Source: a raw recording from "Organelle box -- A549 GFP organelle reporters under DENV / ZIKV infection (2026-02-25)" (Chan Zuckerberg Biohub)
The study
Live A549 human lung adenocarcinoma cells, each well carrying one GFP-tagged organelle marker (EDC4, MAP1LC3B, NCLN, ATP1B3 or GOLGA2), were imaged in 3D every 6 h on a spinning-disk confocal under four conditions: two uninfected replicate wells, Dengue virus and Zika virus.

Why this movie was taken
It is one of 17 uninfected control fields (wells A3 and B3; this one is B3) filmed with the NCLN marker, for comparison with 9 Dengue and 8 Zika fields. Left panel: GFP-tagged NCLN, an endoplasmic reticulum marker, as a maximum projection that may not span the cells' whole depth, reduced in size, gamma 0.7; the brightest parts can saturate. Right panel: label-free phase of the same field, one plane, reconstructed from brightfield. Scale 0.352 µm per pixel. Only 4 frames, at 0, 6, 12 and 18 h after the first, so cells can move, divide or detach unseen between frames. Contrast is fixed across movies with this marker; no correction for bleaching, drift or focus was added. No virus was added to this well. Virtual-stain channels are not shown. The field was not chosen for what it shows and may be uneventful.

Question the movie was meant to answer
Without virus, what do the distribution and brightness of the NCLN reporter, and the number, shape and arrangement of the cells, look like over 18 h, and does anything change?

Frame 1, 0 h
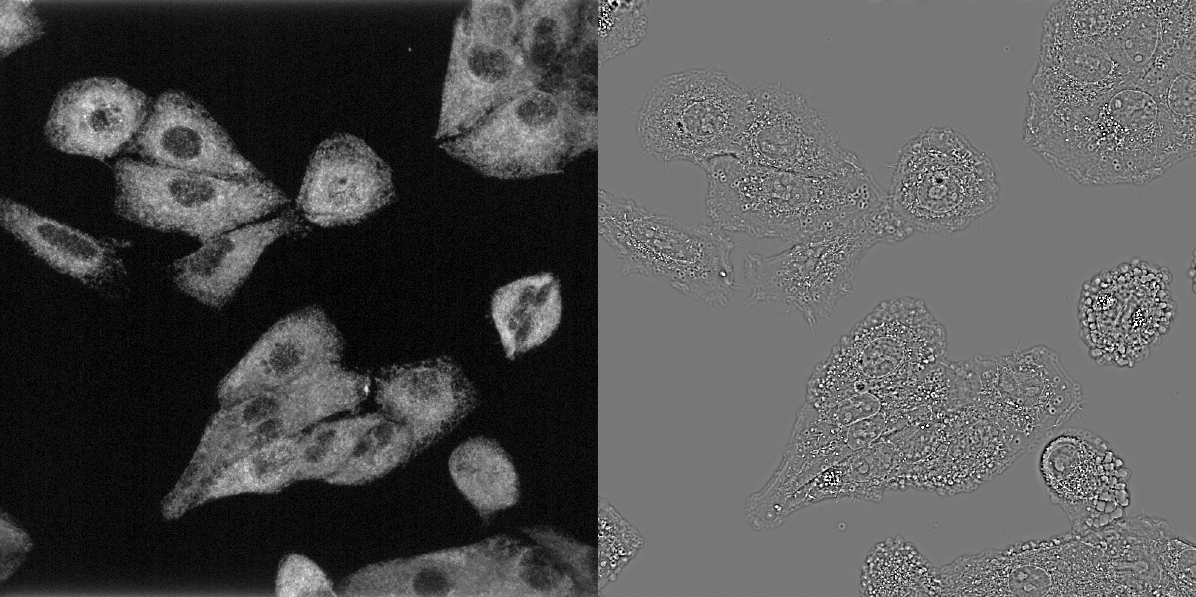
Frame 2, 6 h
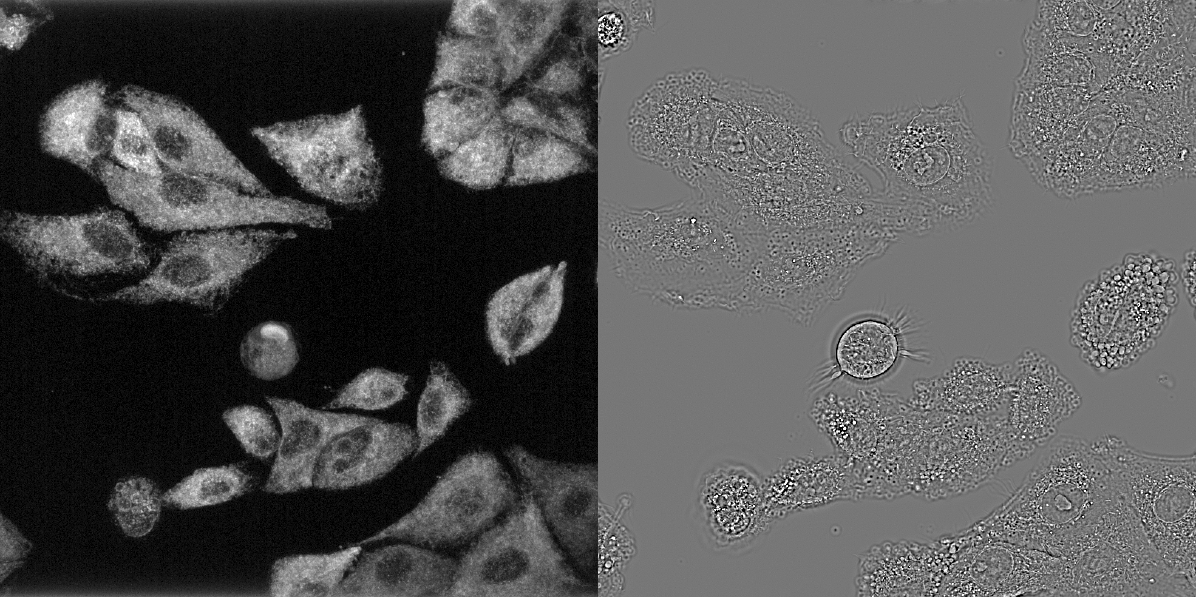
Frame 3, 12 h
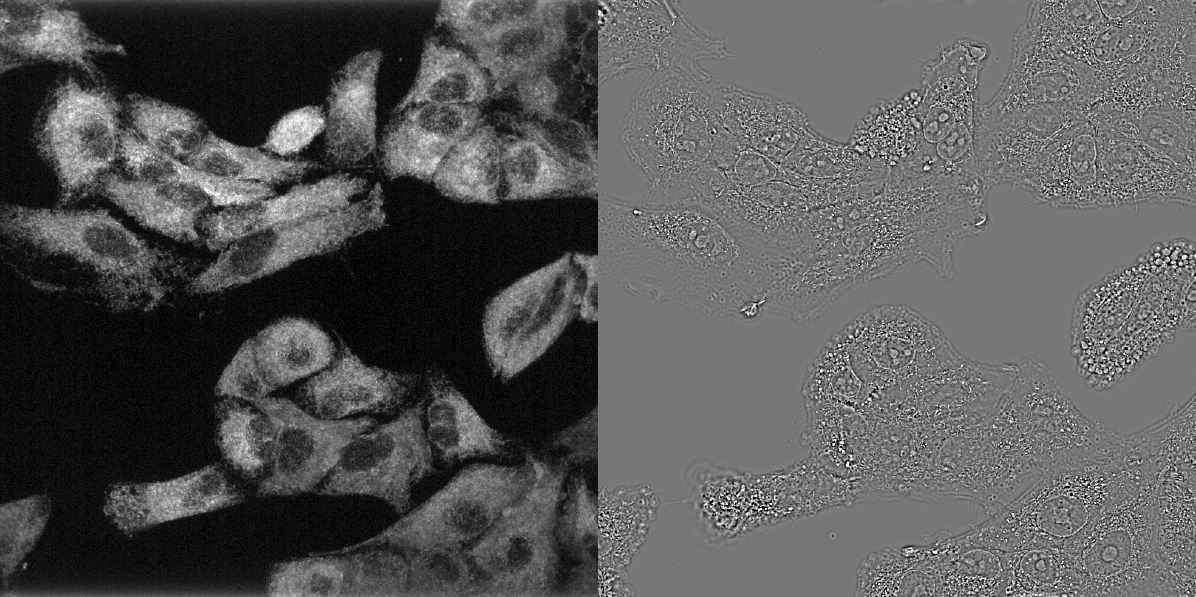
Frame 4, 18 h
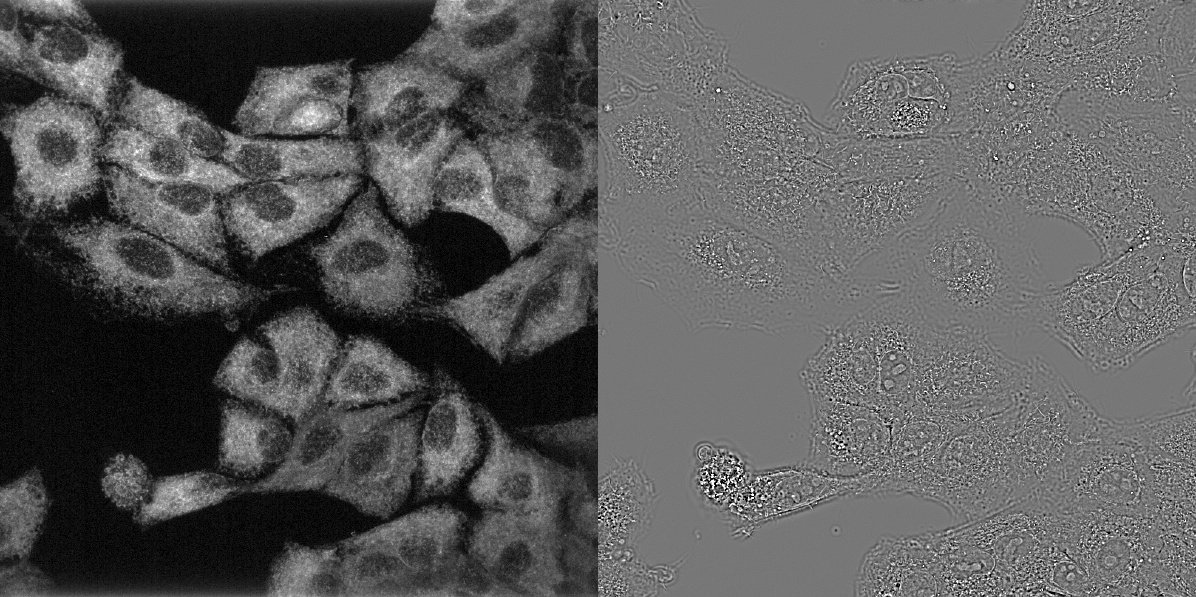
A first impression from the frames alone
Two joined cells keep blebbing across 12 h, then flatten into two ordinary nucleated cells. The doublet is covered in blebs in phase at 0, 6 and 12 h while its footprint grows. At 18 h it is nearly bleb-free, spread and touching the right-hand island, with one nucleus on each side of a junction. Blebbing after division or plating usually resolves much sooner, and apoptotic blebbing normally ends in fragmentation, so neither timing fits easily. The midline keeps nearly the same direction throughout, and the elongated nuclei lie along it. That mirror symmetry suggests sister cells which put adhesion to each other ahead of spreading. Inference: cortical contractility stayed high until the cells had gained enough adhesion, or until they met the island. Continuous blebbing between frames is assumed, not seen.

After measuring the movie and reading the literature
Blebbing cell pair survives and slowly flattens
Two joined, uninfected lung cancer cells were covered in surface bubbles at 0, 6 and 12 h, yet they did not die: they spread, the bubbles thinned out, and by 18 h they looked like ordinary flat cells.

What cannot be tested comes first: with four frames 6 h apart and no myosin, adhesion or caspase reporter, neither unbroken blebbing nor its cause can be shown. The rest concerns one doublet.

The first reader saw something real. Two joined A549 cells are covered in blebs at 0, 6 and 12 h and are flat, nucleated and almost bleb-free at 18 h. The blebs sit outside the NCLN footprint and carry little or no ER signal. The footprint grows from 565 to 686 to about 940 µm² and rim texture falls 42.5, 32.9, 26.2, 15.9, the last value being only roughly comparable.

An overlapping field, uninfected2_1, gives a second shot of the same doublet in each round. The interior matches between shots while the rim matches poorly at 0, 6 and 12 h, and well at 18 h. After blurring, the rim match is still low at 0 and 6 h (0.28, 0.30) but partly returns at 12 h (0.39), against 0.79 at 18 h. Most bleb detail was therefore changing between shots at 0 and 6 h, perhaps less at 12 h. This is not true of all blebs: another blebbed cell matched at 0.70. The gap between shots is unknown, and a focal difference could contribute.

The same field changes the account of contact. By 12 h the doublet touches another isolated cell that had been blebbed; the doublet is still blebbed then, and that neighbour is already mostly smooth. Texture fell before contact, which favours gradual spreading. Yet a third blebbed cell lost its blebs as it joined an island, so contact remains a serious rival.

Counts limit the claim. Of three isolated, heavily blebbed objects in this well at 0 h, two were blebbed at 6 h and one, the doublet, clearly at 12 h. None of four independent movies repeats the 12 h course; two of four (Dengue, Zika) hold a doublet blebbed at 0 and 6 h and smoother at 12 h, and the other uninfected well has none.

The projection affects GFP only; the blebs are in single-plane phase, in two separate fields, beside smooth cells, so processing is an unlikely source. The seam keeps its direction only within about 20°, and no division was seen: sisters, and mutual adhesion put ahead of spreading, remain inference.

The nearest paper opened, PMC6414319, describes dynamic, non-apoptotic blebbing that stops as plated cells attach and spread, typically within an hour. PMC10778383 finds 0-5% spontaneous blebbing in untreated HT1080. What is left is duration, in one doublet of unknown plating time. I judge this a confirmed, largely ordinary event.

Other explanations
1. Contact with neighbours ends the blebbing (about 30% as main route; the two can act together). For: cell C lost blebs by 6 h as it joined an island, the neighbour was mostly smooth at 12 h when touching, DENV_6's doublet smoothed when touching others, and the doublet's clearest change follows contact. Against: its rim texture fell before contact, it was still blebbed in contact at 12 h, including on its right side (31.4), and ZIKV_8's doublet smoothed with no contact visible, though it is cut by the frame edge.
2. Separate short bouts in the same cells (about 15%): not excluded by three times.
3. Slow or nearly static blebs (about 15% at 12 h; low at 0 and 6 h): partial rim match at 12 h.
4. Apoptosis (about 2%): survival is against it.
5. Processing artefact or focus (about 3%): seen in two fields, interior matched, smooth cells in the same frame. A focal difference between shots could still lower the rim match of tall blebs.
6. Replacement by other cells (under 3%): seam, place and two-cell form persist.
Sister origin: division not seen; plated neighbours would look the same.

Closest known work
PMC6414319 (opened, passages): the nearest. Freshly plated human embryonic stem cells, and fewer cells of other types, bleb dynamically with myosin II, distinct from apoptotic blebbing, and stop as they attach and spread, typically within an hour; laminin shortens it and FAK inhibition prolongs it. Same: non-lethal blebbing that gives way to spreading. Differs: single stem cells, dense imaging, about an hour. Left as new: only the longer duration, in one A549 doublet of unknown plating time.
PMC10778383 (opened, passages): 0-5% of untreated plated HT1080 cells bleb spontaneously; daughters bleb at their poles as they re-spread. Same: a blebbing minority among normal neighbours. Differs: fibrosarcoma, no 12 h doublet history in the passages read.
Abstracts only: PMC5454083 (hormone-induced blebbing for at least 90 min), PMC4807848 (bleb-like protrusions store surface in rounded cells), PMC10329692 (neuronal cells recover from stress blebbing). No A549 case turned up, weak evidence since the search sees only titles and abstracts.

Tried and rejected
Whole-field phase correlation is uninformative (0.19-0.21 where GFP gives 0.9), so rim and interior were tested separately. My first reading, that blebs had fully turned over at 0, 6 and 12 h, was narrowed after blurring and after cell C's blebs were found to match between shots. Whole-object areas at 12 and 18 h were rejected because of merging. Share of rough free edge, 0 to 18 h: uninfected2_2 0.25 to 0.12, uninfected2_1 0.40 to 0.16, uninfected1_6 0.23 to 0.10, uninfected1_5 0.20 to 0.18 (no clear fall), DENV_6 0.35 to 0.43 and ZIKV_8 0.23 to 0.40 (rise). The index also counts granules and debris, which are visible in the infected fields, so it is not used to compare infection states. Phase seam angle at 18 h is unreliable (coherence 0.19).

